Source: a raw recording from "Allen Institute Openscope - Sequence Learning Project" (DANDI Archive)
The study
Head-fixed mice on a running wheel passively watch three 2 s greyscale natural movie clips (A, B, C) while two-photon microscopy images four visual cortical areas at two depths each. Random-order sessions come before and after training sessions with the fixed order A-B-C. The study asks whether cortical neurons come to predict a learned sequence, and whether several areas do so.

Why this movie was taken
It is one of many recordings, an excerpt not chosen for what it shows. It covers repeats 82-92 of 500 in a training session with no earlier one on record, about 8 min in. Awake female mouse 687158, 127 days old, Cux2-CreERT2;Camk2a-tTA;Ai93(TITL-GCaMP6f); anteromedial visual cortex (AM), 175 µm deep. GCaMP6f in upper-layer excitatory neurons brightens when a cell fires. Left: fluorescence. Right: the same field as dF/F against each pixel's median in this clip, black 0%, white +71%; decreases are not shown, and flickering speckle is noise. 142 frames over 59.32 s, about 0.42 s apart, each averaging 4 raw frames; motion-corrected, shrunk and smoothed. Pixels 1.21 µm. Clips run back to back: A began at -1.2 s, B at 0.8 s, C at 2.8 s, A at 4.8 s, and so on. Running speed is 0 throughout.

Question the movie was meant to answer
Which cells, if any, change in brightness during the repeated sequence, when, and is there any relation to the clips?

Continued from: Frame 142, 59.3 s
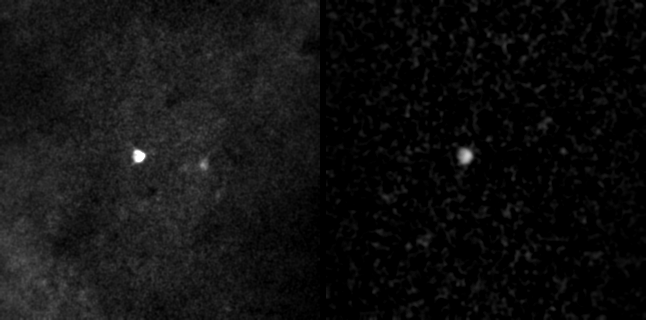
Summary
This patch of AM layer 2/3 is mostly quiet, with a few excitatory neurons firing briefly and separately, or in small, short-lived groups. Calcium enters with spikes and is then cleared, so each GCaMP6f rise is a smeared report of firing. Two neurons dominate. The brightest cell's neighbour bursts repeatedly: at 11.8, 14.3-14.7, 23.6, 25.2-25.7, 29.0 and 47.5-48.0 s, with weaker refiring near 16.0 s. Calcium spreads through its dendrites, probably with back-propagating spikes, and leaves them faster than the soma. The brightest cell shows no clear rise until 54.7 s, fires a short burst peaking at 55.1 s, then a stronger one at 56.8-57.6 s, and is still clearing calcium at 59.3 s.

Smaller groups rise together in A (11.8 and 47.5-48.0 s, largely the same cells) and in mid-B (38.3 s), and a pair rises early in three successive C clips (9.3, 15.1 and 21.5 s). Most fade within one to two seconds, suggesting brief shared drive ended by falling input or recruited inhibition; neither was measured.

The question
Partly. The movie clearly shows which cells change and when, but not that the clips cause it. The soma above the brightest cell has the best link: it is up about 1.0-1.2 s into A at 0.0, 11.8, 24.0 and 48.0 s, and faintly late in A at 30.7 s, yet dark throughout four other A clips. This clustering exceeds chance when timing is shuffled within cycles (p about 0.003, one of 18 cells tested), but rests on few events. A lower-edge cell clusters similarly in early A, on three events. The neighbour also bursts in B, and near A's start at 29.0 s. The pair's lower cell starts 0.2-0.6 s into C three times but then stops; its side cell is also active in A at 0.0, 11.8 and 47.5 s. The brightest cell's bursts occur in one cycle only. In a recording of what looks like the same field a day later, the soma above showed no mid-A preference, while the pair's lower cell rose mostly around the start of B and again early in C. Prediction cannot be tested without random-order or omitted clips.

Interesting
1. The soma above the brightest cell rises mid-A at 0.0, 11.8, 24.0 and 48.0 s, roughly multiples of 12 s, or every second cycle. A slow excitability or arousal rhythm might gate an A response. Low confidence: few events, the A near 36 s is dark, and the next-day recording shows no such preference. Test across all 500 repeats with pupil size, and with changed clip durations.

2. At 12.6 s a patch in line with one of the neighbour's upper branches stays bright after the others empty. The same spot brightens at 26.9-27.3 s while the branches are dark, and at 37.4 s while the neighbour is silent. An overlapping part of another cell therefore fits better than slow clearance; a local dendritic calcium event remains possible. Low to moderate confidence. Test with a thin z-stack, then faster dendritic imaging and local blockade of NMDA receptors.

3. The brightest cell's high baseline coexists with a large burst (57.6 s), so its sensor is not saturated. It may express more sensor or fire tonically. Confident about the spare range, unsure of the cause. Test with targeted cell-attached recording, or a co-expressed reference fluorophore.

